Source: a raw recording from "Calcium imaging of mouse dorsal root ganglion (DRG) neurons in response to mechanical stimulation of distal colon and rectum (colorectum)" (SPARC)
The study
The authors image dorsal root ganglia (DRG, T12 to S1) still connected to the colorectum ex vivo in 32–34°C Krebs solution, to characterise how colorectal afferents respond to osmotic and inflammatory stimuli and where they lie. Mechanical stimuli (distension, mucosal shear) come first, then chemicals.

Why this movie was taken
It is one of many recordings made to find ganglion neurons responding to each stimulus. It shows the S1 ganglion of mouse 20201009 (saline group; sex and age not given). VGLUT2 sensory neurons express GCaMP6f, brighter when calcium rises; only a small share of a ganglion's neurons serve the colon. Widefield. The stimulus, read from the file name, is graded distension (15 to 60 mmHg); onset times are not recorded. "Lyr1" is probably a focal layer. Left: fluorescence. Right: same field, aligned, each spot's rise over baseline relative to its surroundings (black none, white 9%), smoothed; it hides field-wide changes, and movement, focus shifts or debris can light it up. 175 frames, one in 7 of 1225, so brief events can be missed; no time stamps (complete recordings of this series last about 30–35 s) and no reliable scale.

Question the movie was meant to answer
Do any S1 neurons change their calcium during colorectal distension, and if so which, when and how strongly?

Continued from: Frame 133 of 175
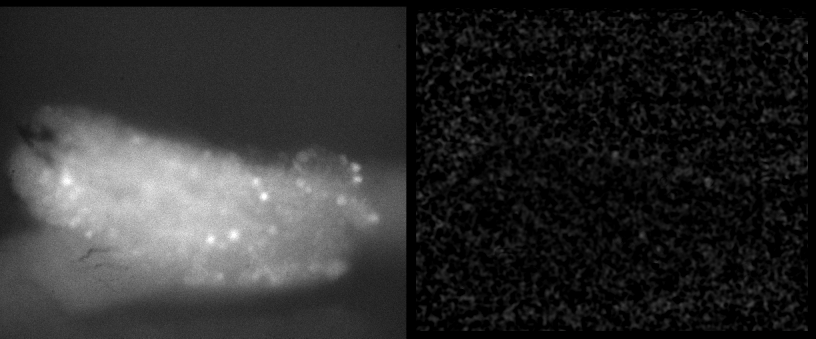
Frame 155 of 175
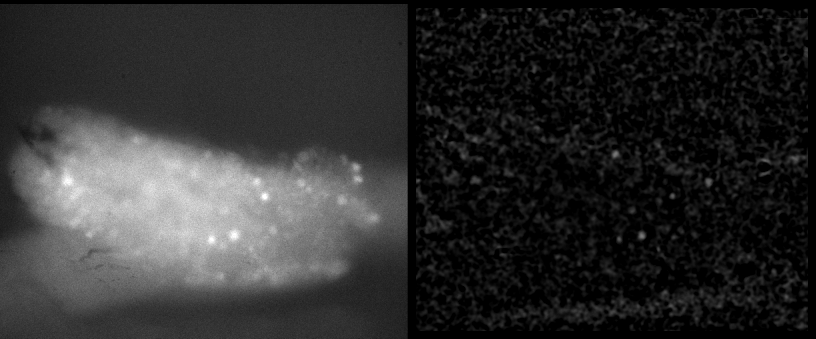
The ganglion stays near its starting position, and two sites brighten briefly in a way that no step explains. No fifth displacement comes in about 4 s, if the recording has the usual length, which fits the end of a four-step distension series.

A compact, soma-sized spot near the torn end appears within about 0.4 s, peaks around frames 139 to 140 and fades over the next second. It stays in place while bright, and its local raw fluorescence rises about 6%, so a burst in one neuron fits. It comes roughly 1.5 s after the last release, so it is spontaneous or a late after-response, not firing under pressure. A softer one at the lower corner of the narrow end peaks slightly later, near frames 142 to 143, and fades while sliding by about half a soma width; drifting debris is as likely there.

One upper-pair soma, the lower pair, an upper-margin soma and one toward the narrow end strengthen slowly together. The ganglion is creeping back to its starting position over the same period, so gradual refocusing is likelier than coordinated firing.

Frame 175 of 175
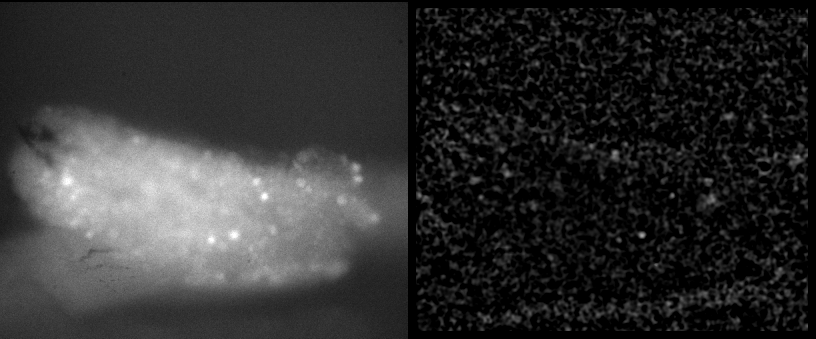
One neuron between the upper mid-ganglion pair and the narrow end gives the most sustained candidate calcium rise of the movie. Its soft spot is absent, climbs within about 1 s to about 5% in the map and 7 to 8% in raw local fluorescence, holds for roughly 2 s and is fading, more diffuse, at the end, if the recording has the usual length. Repeated spikes could balance calcium entry against clearance to give this plateau. The upper pair's soma and its immediate neighbour barely change and the tissue stays put, so refocusing explains it poorly. It sits at the same site as the rises during the third and fourth displacements, so it is probably the same cell.

The rise begins more than 5 s after the last release, with the ganglion at rest, so held pressure cannot be driving it. Spontaneous activity fits best. The final loss coincides with coarser map grain, so its decay is uncertain.

Overall, the movie offers a few intermittently active neurons, each rising by several percent, and none that follows the graded distension.

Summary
Sensory neurons in the S1 ganglion send endings to the gut. Stretch there should trigger spikes that invade the soma, admit calcium and brighten GCaMP6f cell by cell. Times assume a 30–35 s recording.

Mostly, the ganglion was pulled. It was displaced four times, in frames 8–32, 41–64, 73–97 and 106–130, each for about 5 s with about 1.5 s of rest between. Displacement grew roughly 1 : 1.5 : 2 : 3. This matches the published 5 s distension steps at 15, 30, 45 and 60 mmHg [PMC6513768]. During each hold, increasingly from the second, mid-ganglion somata blurred while the narrow end and lower corner sharpened, which indicates tilting.

Against this, four sites probably hold active neurons. A narrow-end cell brightened about 7% in frames 11–24. An upper mid-ganglion cell fired several bursts between frames 8 and 58. A cell beyond the upper pair rose near frames 85 and 115 and, most strongly, from 158 to the end. One near the torn end fired once near frame 140.

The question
No S1 neuron follows the pressure steps. If displacement marks the steps, the best-timed candidate is the narrow-end cell, which starts about 0.6 s into the first step and fades before it ends. It stays silent in later steps although that region is then in sharper focus, whereas low-threshold muscular afferents respond at all four pressures [PMC6513768]. The upper mid-ganglion cell starts with the first step but also fires between steps and stops during the second; blur weakens the evidence from later steps. The cell beyond the upper pair begins rising before the third step and peaks after the last, and the torn-end cell fires after release.

The strongest signal, the lower-corner patch, grows with displacement alongside folds and a crease, so refocusing explains most of it. Few responders are expected: S1 held 8.3% of colorectal afferents found in earlier work, against 90.8% in L6 [PMC6513768]. Blur and one frame in seven mean that weak or brief responders could be missed.

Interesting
1. Distension probably moves the ganglion in proportion to pressure. A second recording of this ganglion shifts at the same frames, an L6 ganglion from another mouse does so for the last three steps, and a recording with mucosal shear shows no such shifts. Confidence: high that these are the steps, moderate that nerve tension is the cause. Test: record pressure with the images, and tug the nerve without inflating the gut.

2. The narrow-end cell could be a rapidly adapting afferent that failed to recover, or a spontaneous burst that happened to follow the first step. Confidence in calcium: moderate; in a distension response: low. Test: repeat the first pressure several times and analyse every frame.

3. The other active cells fire without following pressure, so spontaneous activity may contaminate any count of responders. Confidence: moderate. Test: record without distension, trace colonic neurons retrogradely, then cut the nerve.

4. Stretch-sensitive neurons could be hidden under the lower-corner refocusing. Confidence: low. Test: add a calcium-insensitive red reporter and image several planes.

